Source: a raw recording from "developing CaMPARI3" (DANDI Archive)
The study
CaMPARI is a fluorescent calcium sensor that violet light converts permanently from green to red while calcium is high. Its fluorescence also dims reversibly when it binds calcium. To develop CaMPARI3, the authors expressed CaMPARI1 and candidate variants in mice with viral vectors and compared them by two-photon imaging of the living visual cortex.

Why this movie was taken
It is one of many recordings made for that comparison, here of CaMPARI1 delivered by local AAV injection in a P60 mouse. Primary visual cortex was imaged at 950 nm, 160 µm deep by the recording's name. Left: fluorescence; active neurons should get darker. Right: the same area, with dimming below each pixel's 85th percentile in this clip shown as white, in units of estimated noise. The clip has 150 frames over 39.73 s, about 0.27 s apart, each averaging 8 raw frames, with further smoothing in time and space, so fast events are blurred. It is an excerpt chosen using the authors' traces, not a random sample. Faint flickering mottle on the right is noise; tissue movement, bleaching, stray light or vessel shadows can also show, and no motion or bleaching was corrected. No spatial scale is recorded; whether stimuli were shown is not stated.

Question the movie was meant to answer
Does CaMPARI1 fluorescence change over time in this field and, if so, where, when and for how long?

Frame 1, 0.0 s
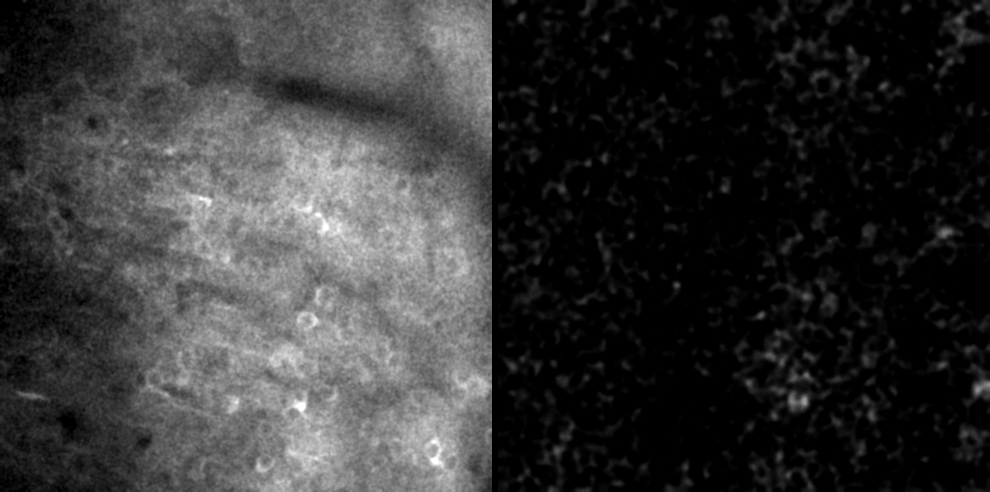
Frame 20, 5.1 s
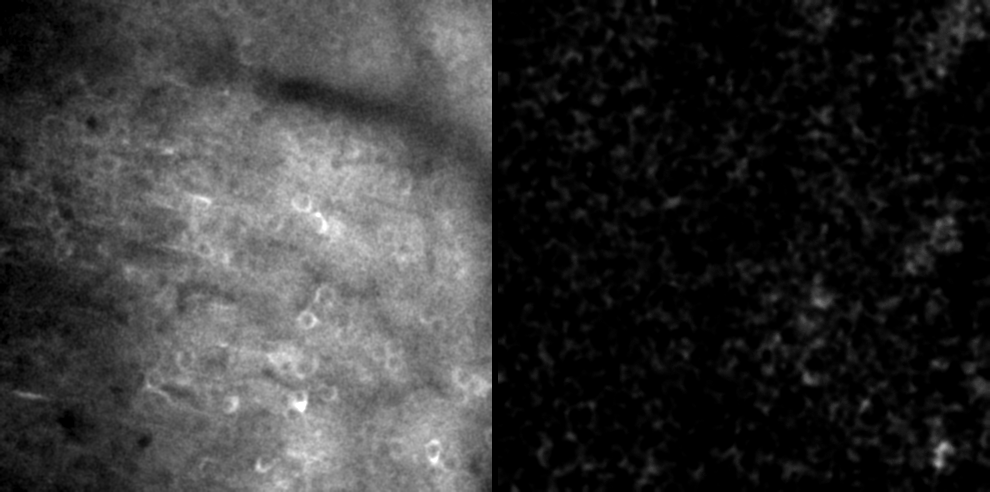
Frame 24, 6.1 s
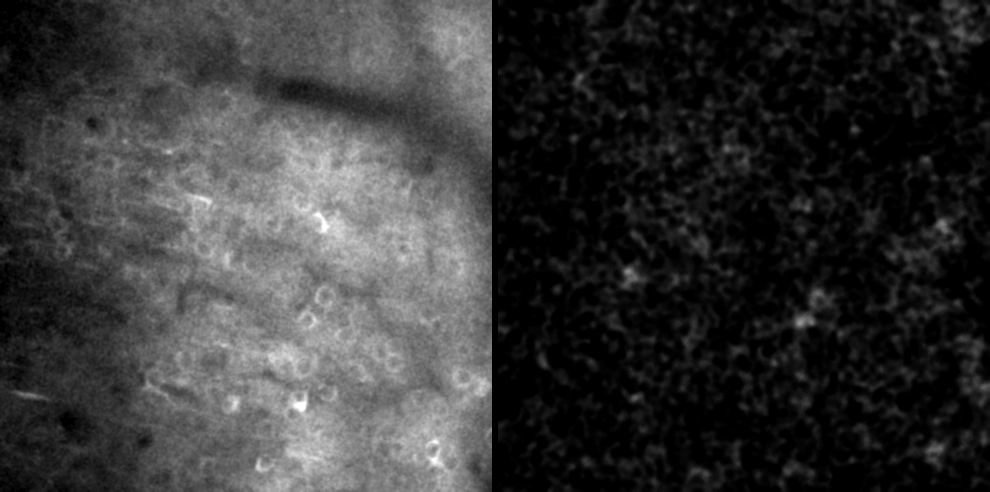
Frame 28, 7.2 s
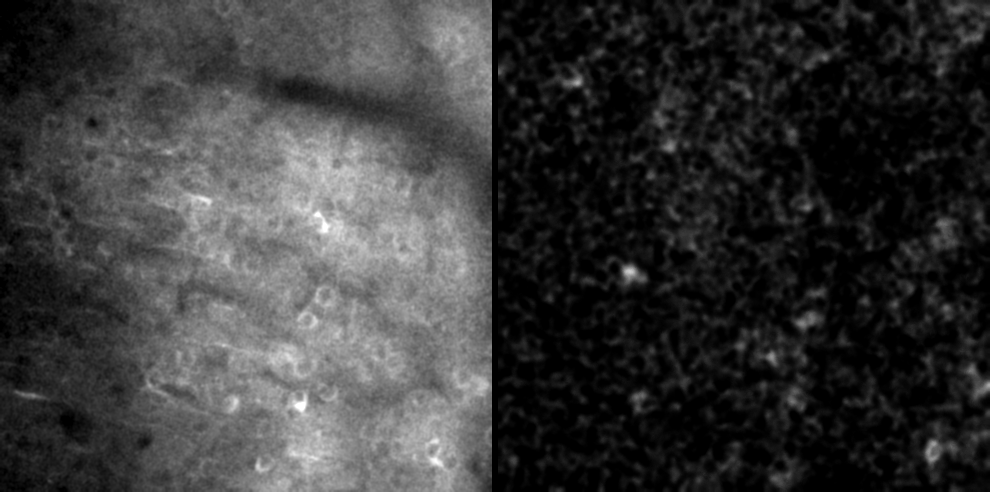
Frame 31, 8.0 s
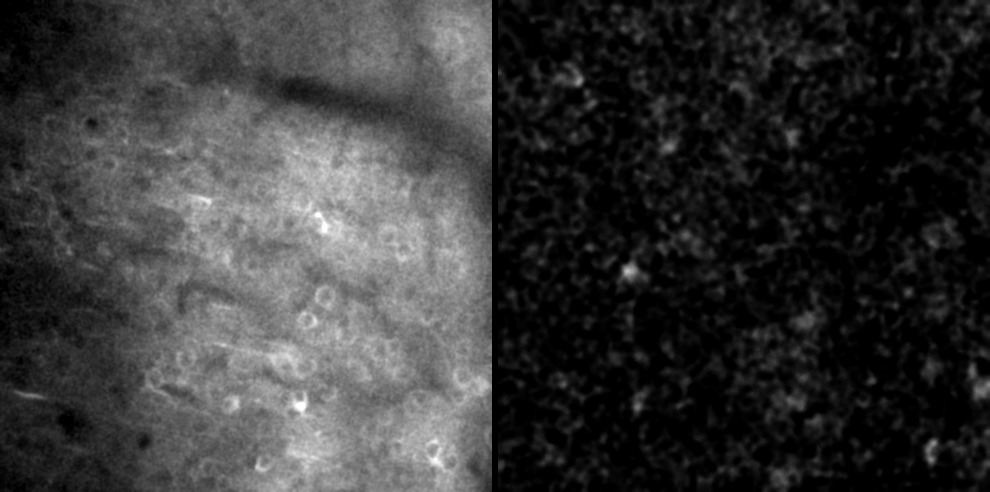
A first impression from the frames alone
Two sites take turns dimming, roughly every 9-14 s. The limb dims around 5, 14, 27 and 38.5 s. The very bright lower neuron dims at about 0, 10, 21 (weakly) and 34.5 s, so the two alternate through the clip. The limb's later spells (13-16, 25-28 and 37-39 s) also fall when most other responders are at reference and the field is fairly bright. The notes describe the limb's repeats and the shared active periods, but not this alternation. One reading is a cell that fires in the opposite phase of a slow population rhythm. A rival reading is slow vasomotion, known in cortex at around 0.1 Hz, tilting the tissue so that different bright edges dim at opposite phases. Four cycles is very few, and the event at 21 s is weak.

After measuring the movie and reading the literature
Two brain sites dim alternately every twelve seconds
In this clip of mouse visual cortex, a branch beside one neuron dims about half a cycle out of step with most other active sites, on a roughly 12-second cycle that lines up with the start of the recording in six of six recordings, which suggests, but does not prove, an on-off visual stimulus rather than a free-running brain or blood-vessel rhythm.

What could not be tested comes first: there is no stimulus log, no focus reference and no calcium-insensitive channel, so the cause of the alternation is inferred.

The turn-taking is in the pixels. The limb beside the corner neuron is lowest near 5, 14, 27 and 39 s, and the bright lower neuron near 0, 10, 22 and 35 s. They are dim together about half as often as expected. It is not clean: the 22 s event is weak and broad, the limb has extra shallow dips, and both are dim at the end. The pair was picked by eye from 325 possible pairs, four of which are as negative, and one of two phase-randomised tests misses 0.05.

Both sites follow one cycle of about 12 s, half a cycle apart; with a 12 s sinusoid removed the negative correlation is gone. Population dimming near this period, aligned to the start of the recording, is present in 6 of 6 recordings from 3 mice. The alignment disappears when clips are timed from their own start or centre, so excerpting around a dip did not produce it. Averaging 8 frames and 0.4 s smoothing are too short to make a 12 s cycle, and the percentile baseline on the right panel cannot explain agreement with the left. The evidence is modest, p about 0.01-0.05, and 0.041 with mice as units.

A free-running neural or vascular rhythm should not know when acquisition began. The nearest paper opened, PMC9871923, used 4 s gratings then 4 or 8 s of gray with the same sensor and imaging settings; 4 plus 8 makes 12. Against this, the recording length fits 40 trials of 8 s better, and the phase varies by about 4 s between recordings.

Motion speaks partly against a calcium reading: sideways movement shares the 12 s period, and regressing it out halves the limb's 12 s component. Yet the measured shifts predict at most 1.3% change against 20-22% seen, and the limb dims as a whole. Axial movement and blood-flow change remain open.

What is left as new is narrow: one structure, and one further site in the same mouse, dim when most responders do not (3 of 97 sites, two on this limb; 67 in phase; none in the other two mice). Mouse V1 cells suppressed by gratings, including VIP interneurons, are known. Cell type is untested. Stimulus times and the full recording of about 27 cycles would settle it.

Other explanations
1. Spontaneous slow population rhythm. For: near 0.1 Hz, few cycles; alignment p is only 0.01-0.05. Against: should not align to recording start in 6 of 6. About 15%.
2. Vasomotion or tissue tilt. For: field x-motion carries a 12 s component (R2 0.68 here, 0.26-0.49 in the others) and correlates with limb 0.60 and bright cell -0.58; regressing motion out weakens r from -0.57 to -0.35 and limb 12 s R2 from 0.69 to 0.32. Against: rigid shifts predict at most 1.3% change against 20-22% observed in the limb; no dark/bright edge pairs; vessel-shadow 12 s R2 only 0.14, r with limb 0.15. Untested: axial displacement and stimulus-locked blood flow. A sharpness proxy gave r = -0.25 (limb) and 0.02 (bright), not decisive. About 10% as the main cause of the limb dips.
3. Chance in a hand-picked pair. For: p 0.062 on the right panel, four cycles, 8 of 91 equally negative pairs in rec_15977336. Against: limb 12 s fit is R2 0.69; 0 of 3000 AR(1) traces match it (lenient null). About 15%.
4. Direction preference on successive gratings. For: can explain cells with one large event. Against: both sites dim in nearly every cycle. About 10%; not testable without stimulus times.

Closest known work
PMC9871923 (opened, passages): nearest. CaMPARI1 in mouse V1, 950 nm, cells dim during gratings of 4 s plus 4 or 8 s gray. Same: sensor, area, dimming, possible timing. Left as new: one structure in one mouse dimming in the opposite part of the cycle.
PMC7591255 (opened, passages): VIP cells in mouse V1 suppressed below baseline by high-contrast gratings. Same: activity lowest when others are driven. Differs: GCaMP, known cell class, 2 s stimuli with 1 s gray.
PMC10570384 (opened, passages): 4 s grating plus 8 s gray for CaMPARI2 photoconversion. Same: 12 s cycle. Differs: not dynamic dimming.
PMC11023696 (opened, passages): vasomotion near 0.1 Hz and its visual entrainment. Same: time scale. Differs: vascular signal.
PMC6202339 (not opened, abstract only): CaMPARI2.

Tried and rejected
- Rigid lateral shift as cause of the limb dips: too small, no edge pairs.
- Vessel-shadow link: weak.
- 8 s cycle: coherence 0.07.
- Excerpt choice as cause of the shared phase: alignment is lost when timed by clip start or centre.
- Several opposite-phase cells per movie: sites in 342 and 336 in a check did not survive the right-panel and population-reference test.
- Clipped core of the bright cell: discarded.

